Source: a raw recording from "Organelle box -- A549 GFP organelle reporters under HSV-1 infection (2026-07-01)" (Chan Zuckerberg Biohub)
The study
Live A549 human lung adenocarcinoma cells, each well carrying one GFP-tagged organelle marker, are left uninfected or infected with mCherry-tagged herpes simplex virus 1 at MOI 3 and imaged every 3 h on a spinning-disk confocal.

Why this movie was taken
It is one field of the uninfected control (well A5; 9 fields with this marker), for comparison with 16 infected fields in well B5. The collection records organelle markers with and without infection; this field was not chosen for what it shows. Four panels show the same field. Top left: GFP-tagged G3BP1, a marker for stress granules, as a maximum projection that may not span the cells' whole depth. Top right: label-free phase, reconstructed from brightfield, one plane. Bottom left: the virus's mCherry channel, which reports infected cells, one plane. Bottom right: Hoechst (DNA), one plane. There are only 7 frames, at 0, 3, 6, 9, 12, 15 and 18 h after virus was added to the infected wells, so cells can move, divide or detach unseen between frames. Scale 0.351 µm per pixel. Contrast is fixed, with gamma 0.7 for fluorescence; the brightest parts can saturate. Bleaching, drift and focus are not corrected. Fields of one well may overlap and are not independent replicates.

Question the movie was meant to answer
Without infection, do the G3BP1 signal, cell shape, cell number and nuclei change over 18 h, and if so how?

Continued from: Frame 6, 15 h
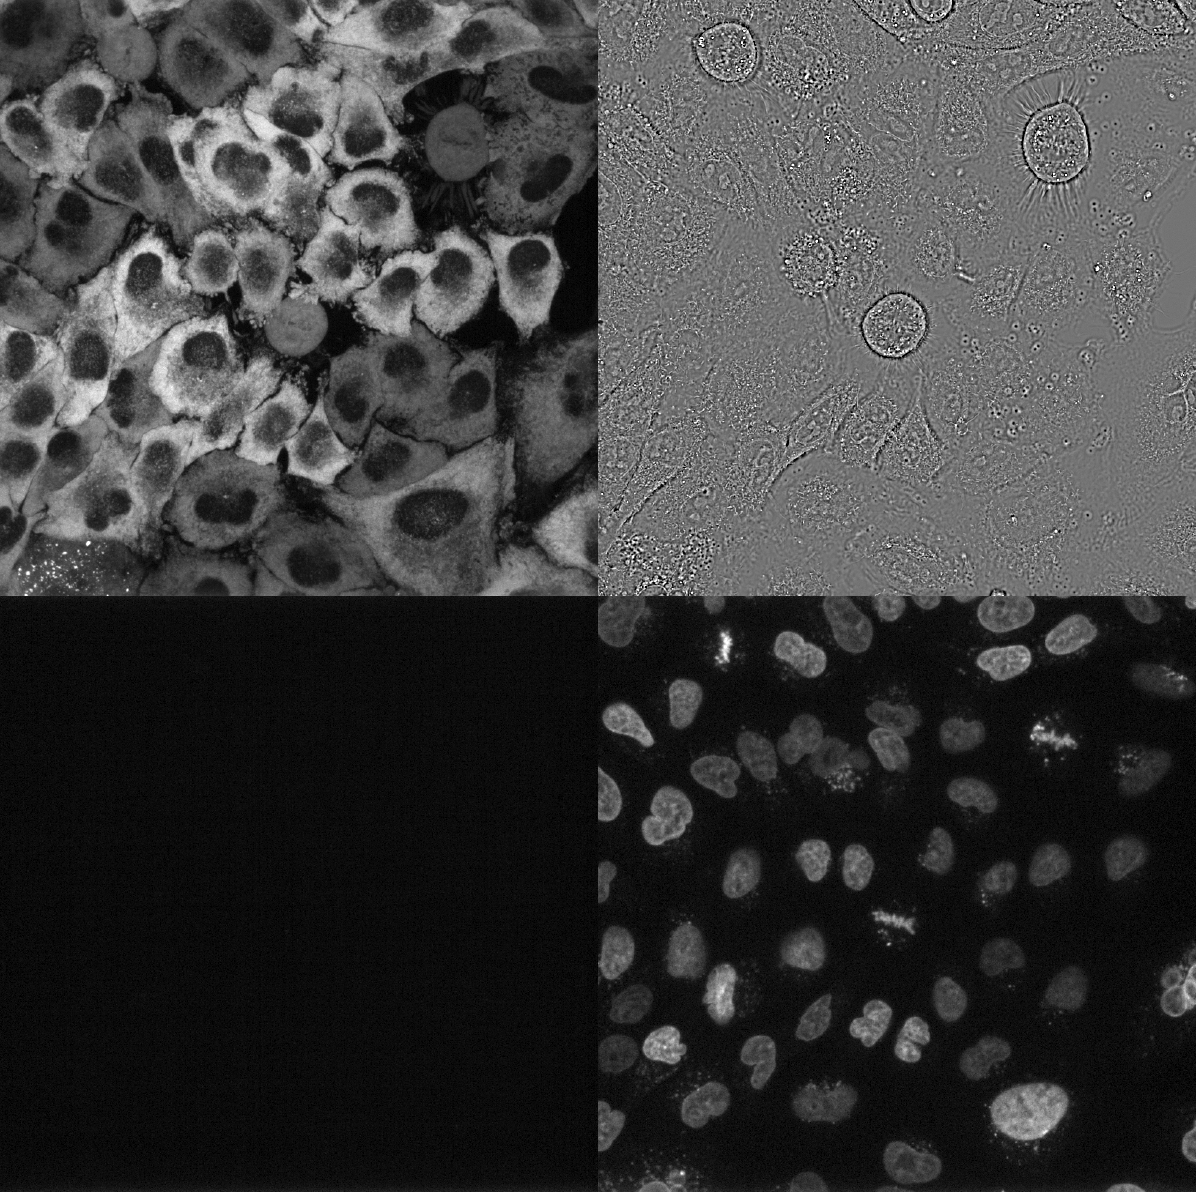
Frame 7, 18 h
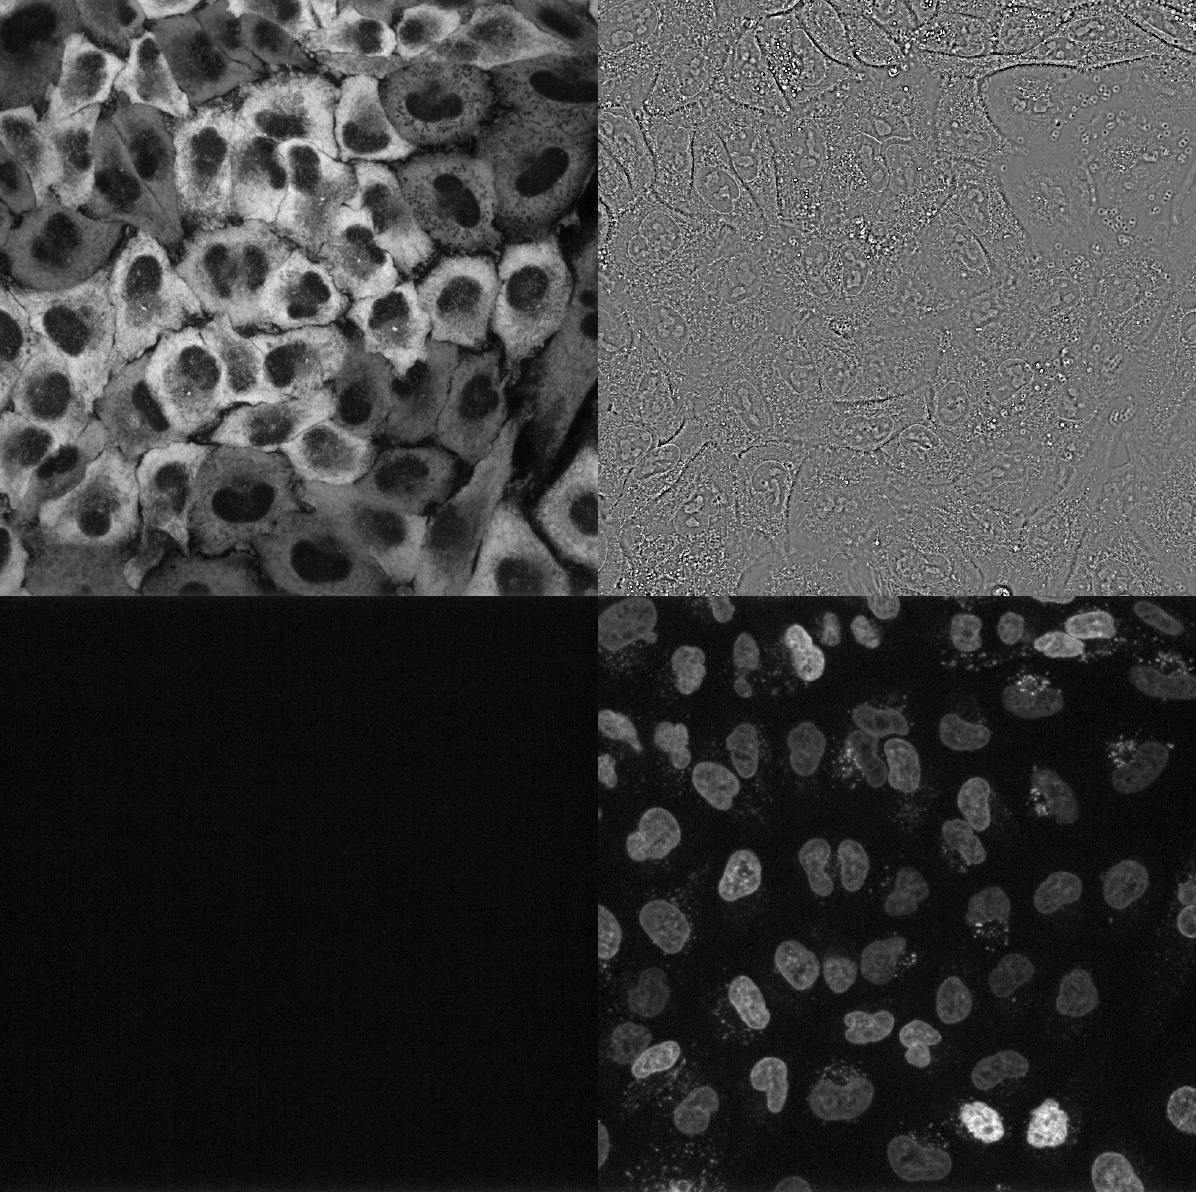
The control island ends in a lull between divisions, nearly confluent and still unstressed. No rounded cell or condensed chromosome plate remains. The large cell that held retraction fibres has become two broad, vacuolated daughters that fill the upper gap, with their G3BP1 signal back near its level before mitosis. The central plate has probably given the two cells whose similarly dim nuclei now lie on opposite sides of its former position, in line with the expected spindle axis. The cell with the largest nucleus has been replaced by two cells with bright, compact, textured nuclei, so it probably passed through mitosis within 3 h.

The lower-left cell has lost its G3BP1 puncta, although its granular phase texture and Hoechst specks persist. Such reversal fits stress granules dissolving as translation recovers and argues against stable aggregates, though a shift in focus or position could contribute.

The 15 h central pair now appears to share one cytoplasm, perhaps through failed abscission or simply tight overlap. Single perinuclear foci remain in some cells, but the one between the nuclear lobes no longer stands out. Across 18 h, proliferation and spreading dominate, with G3BP1 mostly diffuse and mCherry absent.

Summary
This uninfected A549 island fills its free space by division and migration, while G3BP1 stays mostly dispersed, as expected when translation is not broadly stalled. At 0 h, the cells leave wide gaps. Rough counts rise from about 35 nuclei at 0 h to about 65 at 18 h, through division and some entry from outside the field.

Mitotic cells appear at 0 h, three together at 9 h, two at 12 h and three at 15 h, with none at 18 h. The three from 9 h became daughter pairs by 12 h, so mitosis proceeded normally. G3BP1 pervades mitotic cells except at the chromosomes, where its diffuse signal falls by about a quarter to a half, then returns in daughters that exclude it from re-formed nuclei. Protruding lamellae and respreading daughters cut the cell-free area from about 33% at 0 h to 9% at 9 h and 3% at 18 h. Dim interphase cells tend to leave dim daughters, suggesting heritable expression level. One lower-left cell showed about 60 puncta only at 15 h. mCherry stayed absent.

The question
Partly answered. G3BP1 distribution barely changes: it is diffuse and cytoplasmic at 0 and 18 h, with isolated foci, a reversible dimming in mitosis and one punctate cell at 15 h. Cell number and crowding clearly rise, and many cells become smaller and more polygonal (compare 0, 9 and 18 h). Nuclei are more numerous and often smaller. They cycle through condensation, plates and compact daughters (9, 12 and 15 h), while lobed nuclei persist throughout. No clear death is seen, although an out-of-focus Hoechst glow near the lower-left cells at 0 to 6 h could be a loose or dying cell.

One field cannot give well-wide rates. Three other fields of this well also fill in, and no similar punctate cell was found there. Frames 3 h apart hide events and lineages, and bleaching, dye dilution and focus limit intensity comparisons. It cannot show how infection differs; rounding alone lowers G3BP1 signal here, so dim, rounded infected cells need that control.

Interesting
1. The lower-left cell's puncta, seen only at 15 h, could be reversible stress granules in one damaged cell. Confidence is low to moderate: they do not coincide with Hoechst specks, which also outlast them, so dye-filled lysosomes are less likely, but the Hoechst is one plane and focus may explain some of the loss. Test with imaging every few minutes, PABP or eIF3 co-staining, cycloheximide and a lysosomal dye.

2. Single perinuclear G3BP1 foci recur, one in the hollow between nuclear lobes from 6 h to 15 h but not clear at 18 h. They could mark centrosomal protein or a stable aggregate. Their persistence is fairly certain, their identity is not. Test with pericentrin staining, endogenous G3BP1 antibody and photobleaching.

3. The cell with the largest, bright nucleus probably divided between 15 and 18 h, leaving two bright, compact nuclei, each less than half its area. It could be a polyploid cell that still completes bipolar mitosis. Confidence is moderate for division and low for ploidy, since Hoechst uptake varies. Test with frequent lineage imaging, then fixed-cell DNA quantification and chromosome FISH.

